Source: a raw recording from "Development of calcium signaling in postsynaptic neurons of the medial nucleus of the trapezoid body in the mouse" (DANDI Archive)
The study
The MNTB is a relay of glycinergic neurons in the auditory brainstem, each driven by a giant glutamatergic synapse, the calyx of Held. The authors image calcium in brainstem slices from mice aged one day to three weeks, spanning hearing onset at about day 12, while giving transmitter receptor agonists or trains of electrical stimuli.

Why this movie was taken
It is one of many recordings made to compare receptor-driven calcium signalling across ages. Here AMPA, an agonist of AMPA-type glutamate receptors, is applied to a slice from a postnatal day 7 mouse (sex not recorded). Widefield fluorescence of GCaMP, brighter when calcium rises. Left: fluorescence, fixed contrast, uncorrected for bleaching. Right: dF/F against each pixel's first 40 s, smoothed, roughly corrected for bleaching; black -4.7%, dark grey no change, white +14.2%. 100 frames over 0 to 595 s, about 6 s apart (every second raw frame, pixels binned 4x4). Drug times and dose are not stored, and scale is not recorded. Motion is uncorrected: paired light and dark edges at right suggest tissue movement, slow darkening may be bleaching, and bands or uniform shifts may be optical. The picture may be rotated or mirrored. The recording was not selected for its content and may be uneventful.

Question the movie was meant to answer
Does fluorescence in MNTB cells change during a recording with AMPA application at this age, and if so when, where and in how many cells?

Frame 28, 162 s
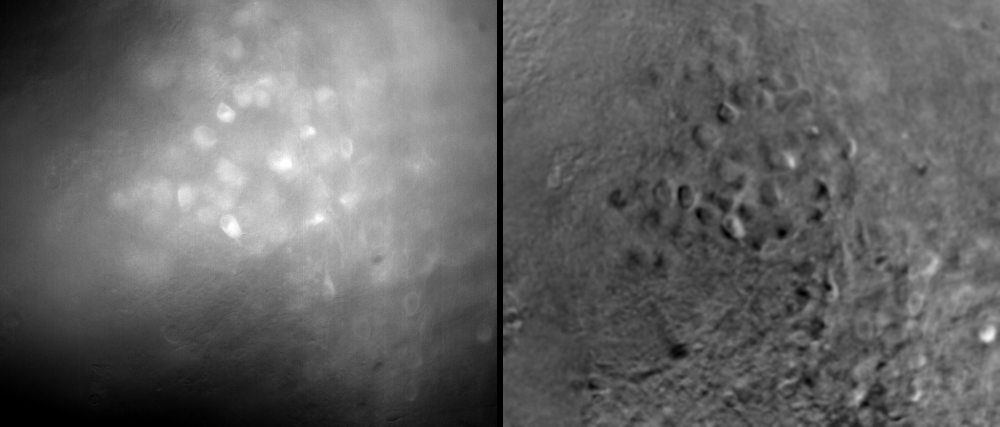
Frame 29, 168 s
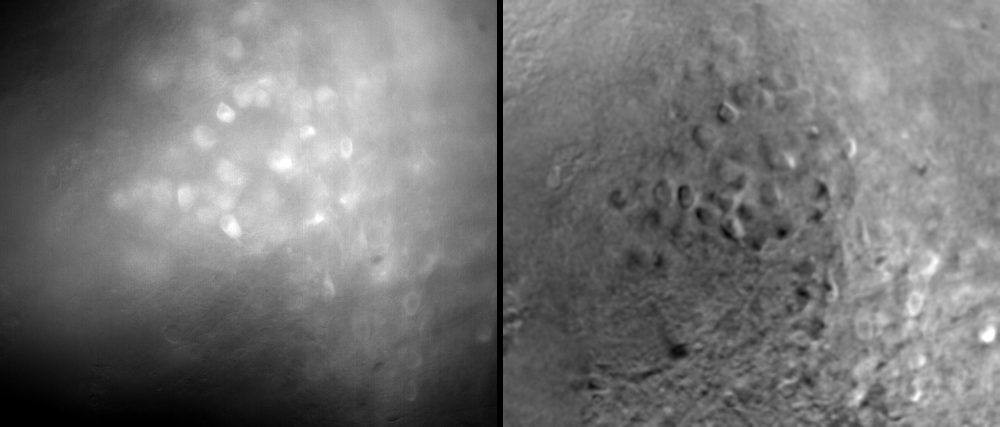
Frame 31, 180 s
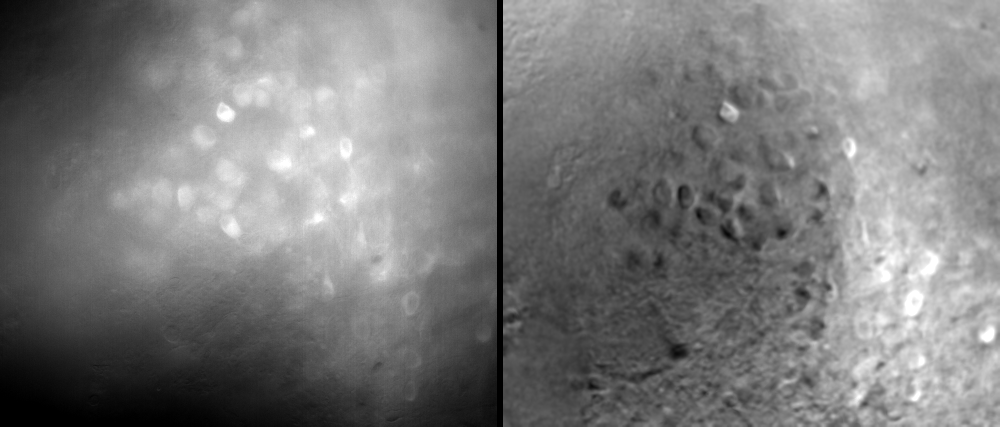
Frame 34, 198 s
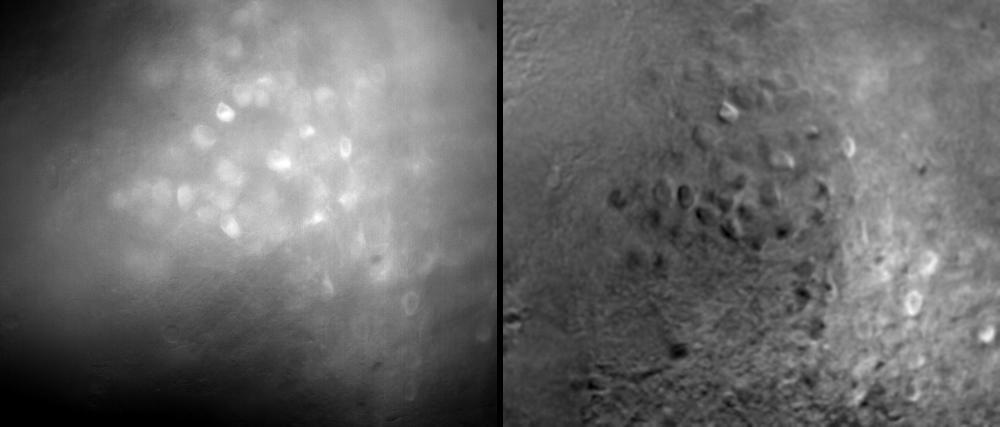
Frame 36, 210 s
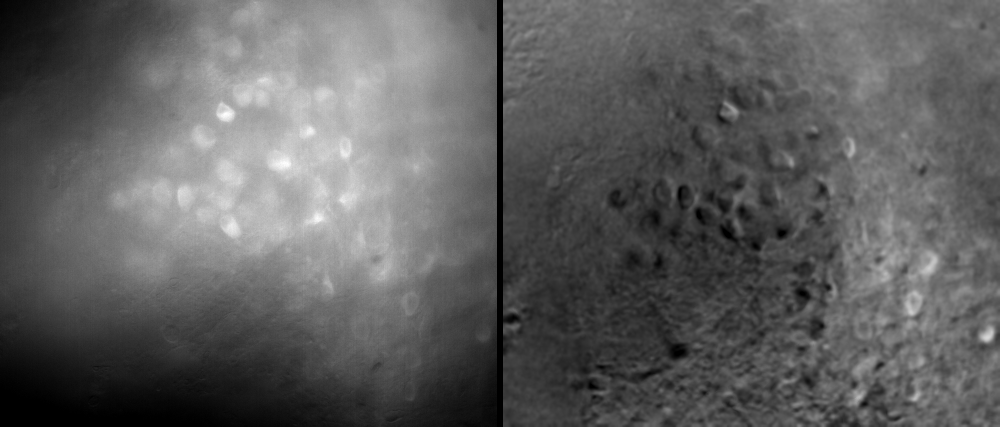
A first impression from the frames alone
A large diffuse calcium rise fills the tissue beside the MNTB cluster and stops abruptly at its border. Seen: between about 156 and 186 s the tissue beside the cluster lightens to nearly 10% above baseline, while the far side gains about 2%. The edge of the rise is narrow and follows the near border of the principal-cell cluster. Most of the roughly 40 principal somata do not rise with it. Known: principal neurons carry AMPA receptors, so a bath agonist would be expected to affect the cluster first. Inference: the responding compartment is probably neuropil, glia, axons or another cell group with higher sensitivity or more GCaMP. A labelling or tissue boundary, or drug access from one side, could also set the edge. An optical band is unlikely, because those run across the full width and this edge does not.

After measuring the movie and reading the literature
AMPA recording: MNTB's neighbours brighten more than its cluster
In three young-mouse slices labelled as AMPA recordings, a brief calcium-indicator rise was larger in the tissue just outside the dense MNTB cluster than within it, where only 10 of 206 detected spots rose above their own surroundings, for a reason not yet known.

What cannot be tested comes first: the drug time is not stored, there is no vehicle or antagonist movie, and neither nuclei nor cell health were stained. Drug causation, tissue identity and mechanism are inferred.

The rise is real. From about 160 s the tissue at the right brightens, peaks near 180 s and halves near 210 s. It gains 214-321 counts (6-9%) against 102 (2.4%) over the MNTB cluster and 32 (1.0%) at the far left. 'Abrupt' is too strong: the 25-75% width is a tenth of the panel, the change declines smoothly through the cluster to about 1%, and the top left also rises.

Could processing have made it? The slope of the supplied panel, its smoothing and its bleaching correction cannot, because registered counts from the left panel show it over about 45 s. Averaging three or four frames, 4x4 binning and skipped raw frames could blur the edge, hide a delay under 6 s and hide weak soma responses.

It repeats in 2 of 2 other P7-labelled movies (8.0 v 2.4%; 6.3 v 3.8%) and reverses in 2 of 2 older ones with a clear cluster. One of the three young movies may be P5 and NMDA. The regions were hand-drawn after viewing.

Single cells: in the three young movies 10 of 206 cluster spots and 15 of 120 outside spots rise over 1% above their surroundings; in P14 167, 37 of 52 cluster spots do. Outside, most of the rise is therefore diffuse, with clear somata in it. In 251 the stricter filter found 6 of 81 inside and 0 of 6 outside, against a purely soma-based story.

The mice express GCaMP6f under GlyT2-Cre. Neighbouring glycinergic neurons and neuropil of the superior paraolivary nucleus or VNTB fit best (0.7).

Why the cluster is quiet is open. I first favoured injured, GCaMP-filled cells by eye. Counting weakened this: 16 of 38 main-movie cluster spots look ring-like yet 1 responds, and in P14 167 only 4 of 42 response-detected cluster spots are ring-like. The score is biased and its first version failed. I now give injury 0.3 and a true regional difference about 0.1, since the paper reports 23% in P7 MNTB cells.

The parts of PMC13679670 read do not describe the surroundings. What is left as new is the pattern in these few movies. Cluster ROIs rise about 2-4% without a soma-specific part; neighbouring glow is a likely but untested source. Needed: viability dye, DNQX, vehicle and an anatomical stain.

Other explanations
(1) True regional/developmental difference in AMPA-evoked calcium: for, 3 of 3 P7-labelled v 0 of 2 older; against, the paper's 23.0% in P7 MNTB cells, N=19, and 256 may be P5 and NMDA. 0.12. (2) Receptor desensitisation, depolarisation or indicator near saturation in the cluster without injury: untested; 0.25. (3) Bright baseline or blur hiding soma responses: absolute counts are also about three times lower in the cluster and the test finds 37 of 52 cluster spots in P14 167, so not the whole account; but spot contrast over surround is only about 7%, so small responses could be missed. 0.1. (4) Drug access from one side: half-rise within about 4 s everywhere, less than one frame, but scattered light from the right would hide a delay in the cluster, so weakened rather than excluded. 0.1. (5) Motion, focus, lamp or band artefact for the main rise: shift about 0.8 px or less, pattern survives registration; 0.03. It may explain the 1% far-left plateau. (6) Glia or other labelled cells: Cre line is glycinergic but leak not excluded; 0.08. Items 1-3 concern the quiet cluster; 4-6 concern the rise; they are not one exclusive list.

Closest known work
Nearest: PMC13679670 (opened, source): same mice, drug and ages; reports MNTB soma responses, not the surroundings. Left as new: the outside-over-cluster pattern in 3 of 3 P7-labelled movies and its reversal in 2 of 2 older ones. PMC11232372 (opened passages): GCaMP-filled neurons in neonatal cortical slices (P8-12) do not join evoked activity; same kind of silence, but other region, GCaMP6s, two-photon, with propidium iodide. PMC4114201 (opened passages): glycinergic MNTB, VNTB and SPN in GlyT2-GFP mice; anatomy, no calcium. PMC4162373 (opened passages): GlyT2 terminals in SPN at adult levels by P7; no calcium. PMC6961283 (not opened, abstract only): AMPA receptor subunit switch at the calyx.

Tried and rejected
Denominator effect: counts keep the pattern. Fixed camera edge: it lies elsewhere in 251 and 256. Drug front: no lag seen, but not decisive. Texture mask: put the main movie the wrong way round (inside 4.5%, outside 2.5%) because the right tissue is textured too; replaced by hand polygons drawn after seeing the maps, so not blind. Ring index: first version failed its positive control and crashed; second version weakens the injury reading. Strict 5% contrast spots, inside/outside >1%: 1/11 v 1/5, 6/81 v 0/6, 2/45 v 2/3. P21 185 soma test unreliable (image shift; median -0.35%, 5 of 25 pass). Focus was sampled every fifth frame only.

